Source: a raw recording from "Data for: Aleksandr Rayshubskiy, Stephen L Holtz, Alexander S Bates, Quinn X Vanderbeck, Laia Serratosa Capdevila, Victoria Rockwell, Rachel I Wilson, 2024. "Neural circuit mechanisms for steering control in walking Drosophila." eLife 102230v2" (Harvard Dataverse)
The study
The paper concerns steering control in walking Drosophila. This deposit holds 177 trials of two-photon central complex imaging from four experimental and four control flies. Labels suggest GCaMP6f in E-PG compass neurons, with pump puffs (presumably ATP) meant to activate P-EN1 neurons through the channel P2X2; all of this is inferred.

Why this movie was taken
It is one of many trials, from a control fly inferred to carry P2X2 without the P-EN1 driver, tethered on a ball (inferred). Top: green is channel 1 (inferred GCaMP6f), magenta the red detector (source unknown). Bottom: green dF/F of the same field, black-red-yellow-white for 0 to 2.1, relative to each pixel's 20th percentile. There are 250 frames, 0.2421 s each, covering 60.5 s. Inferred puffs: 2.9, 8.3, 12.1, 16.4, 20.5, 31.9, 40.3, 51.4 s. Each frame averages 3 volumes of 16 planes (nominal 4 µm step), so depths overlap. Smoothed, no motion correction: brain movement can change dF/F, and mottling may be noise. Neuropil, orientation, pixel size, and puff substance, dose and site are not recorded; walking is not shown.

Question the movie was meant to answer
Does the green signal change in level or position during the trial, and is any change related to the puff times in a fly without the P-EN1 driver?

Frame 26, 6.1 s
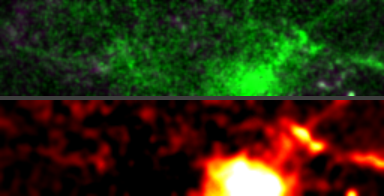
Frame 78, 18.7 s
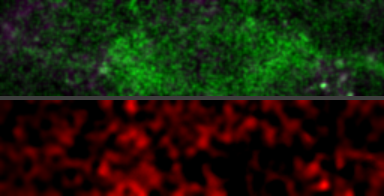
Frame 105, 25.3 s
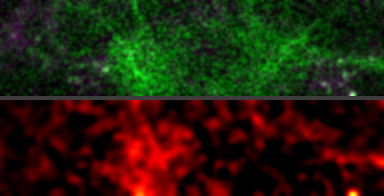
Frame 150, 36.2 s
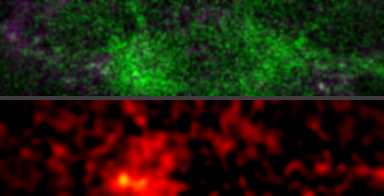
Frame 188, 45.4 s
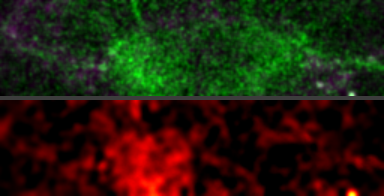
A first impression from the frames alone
Compass-neuron calcium recurs eight times in one sector at near-regular 4-7 s intervals, without a consistent link to puffs. Frames and kymograph: the same sector activates with onsets near 5.1, 10.4, 14.6, 20.7, 26.7, 33.3, 38.8 and 45.8 s, so intervals are about 5.3, 4.2, 6.1, 6.0, 6.6, 5.5 and 7.0 s. Puff spacing is far less regular (3.8 to 11.5 s). Established: E-PG activity tracks heading, so steady turning would return the bump to one sector once per rotation. Inference: persistent turning, a repeated left-right scan, or an intrinsic oscillation of the circuit or arousal state could set the pace. This fly should lack P-EN1 drive, so the rhythm may be a baseline against which puff effects in experimental flies must be judged.

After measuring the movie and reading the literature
A fly's compass signal returns about every 5.5 seconds
In three of three one-minute recordings from one control fly, activity in the brain's compass returned to the same visible spot about every 5 to 6 seconds with no detectable link to the inferred puffs; the likeliest reason is a heading signal repeatedly passing by as the fly turns or scans, but walking could not be checked.

What could not be tested comes first: the fly's turning is not in the movie, depth movement was not measured, and the compass ring is cut off by the field edge. The recurrence is seen; its cause is inferred.

E-PG neurons carry one bump of activity that follows the fly's heading (established; PMC5440168). In trial 6, from a control fly inferred to lack the P-EN1 driver, one visible sector lights up eight times at 3.9-6.8 s intervals (mean 5.8 s, CV 0.17) and then stops for the last 12 s. Green doubles while red rises 15%, and in-plane shift explains 5% of the variance. Averaging three volumes is too brief to make a 5.5 s cycle; mixing planes and cropping can hide the bump's path between events.

The same pace appears in 3 of 3 trials opened from this fly (means 5.8, 5.5, 5.2 s) and in 0 of 3 trials from two others, one of them dim. On a threshold-free score trial 6 alone is borderline (0.40, the null's 99th percentile), but trials 11 and 20, which did not suggest the idea, score 0.59 and 0.71. Against this, trial 20 loses its regularity when small events are dropped (CV up to 0.54), and fly02 trial 13 has weak structure near 5 s. Bumps simulated to wander without bias reach trial 6's CV in at most 0.6% of runs. The claim covers one fly.

Puffs do not detectably set the pace: shift tests p=0.54, 0.79, 0.47, and an onset follows within 2 s of 9 of 23 puffs against 7.6 expected (p=0.30). Hand-timing of puffs, stated in the paper, and small numbers limit this negative.

Direction is not settled. The bump sweeps right-bottom-left in 8 of 9 scorable events of trial 20, 6 of 10 of trial 11 and 2 of 8 of trial 6 (pooled 16 of 27, p=0.44). A ring-wide rotation index is null in all three, and alternating passes in trial 6 are not significant. Repeated turning or scanning is my best explanation, at about 70%; the movies do not say which in trial 6. An internal rhythm setting the pace is possible, at about 15-17%.

The nearest paper is the source, PMC12279373, which says control bumps often move spontaneously and excludes trials with a bump already moving before the puff. I found no periodic return in the passages read. A moving bump is ordinary; the regular return in one fly is the modest addition, and it would matter mainly as a baseline for judging apparent puff effects.

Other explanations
1. Internal pacing, or bump movement not matched to turning: about 17%. For: similar rate in 3 of 3 trials while direction differs. Against: no direct evidence.
2. Chance regularity in a wandering bump: about 6%. For: trial 6 is borderline on the threshold-free score, trial 20 depends on threshold, one fly only. Against: trials 11 and 20 were not used to propose it and exceed the null.
3. Puff response: about 3%. For: the 20.5 s puff falls at an event onset. Against: all puff tests null; no P-EN1 driver (inferred). Caution: small n, and the paper says puffs were hand-timed.
4. Axial or in-plane brain movement: about 4%. For: brief shifts every ~2 s; red in the same sector rises 7-15% and correlates 0.29-0.58, which bleed-through could explain but was not shown to; z not measured. Against: xy shift explains 5-10%; green rises 50-100%; the left lobe falls as the right rises; no phase locking to shifts detected (p=0.22, 0.79, 0.48).
Processing: averaging 3 volumes (0.24 s) is far shorter than 1.5-2 s events and a 5.5 s cycle, and per-pixel dF/F scaling cannot create a rhythm already present in raw green. Mixing 16 planes and cropping can hide the bump's path, so the gaps between events and the direction are affected, not the recurrence. Residual aliasing of a fast movement is unlikely but not excluded.

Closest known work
Nearest: PMC12279373 (opened, passages): same dataset, reports that control bumps often move spontaneously. What is left as new is only the regular 5-6 s recurrence in one fly.
PMC5440168 (opened, passages): E-PG bump tracks turns of a tethered fly in darkness, with drift; no regular return in the passages read.
PMC10881393 (opened, passages): E-PG phase during menotaxis and meandering, with a visual cue; about goals, not periodicity.
PMC13641763 (opened, passages): ant scanning modelled with central complex and an oscillator in the lateral accessory lobe; behaviour and model, no E-PG imaging.
PMC12714015 (abstract only): flies keep a goal angle for days; not periodic turning.

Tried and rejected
Ring rotation index: no significant direction in 3 of 3 trials. Unwrapped population vector: net turns 2.8, 3.7, -5.7 do not match 8, 11, 11 events; unreliable on a cut-off ring, not used, but it does not support one full turn per event. Pooled direction: 16 of 27 leftward, p=0.44. Left-lobe activity after minus before events: p=0.46, 0.43, 0.07. Alternation in trial 6: p=0.32. Locking to brain shifts: p=0.22, 0.79, 0.48. Trial 20 regularity fails at high peak threshold (CV up to 0.54). A last literature search did not run (limit reached). Not possible here: ball yaw, z movement, unwrapped planes.

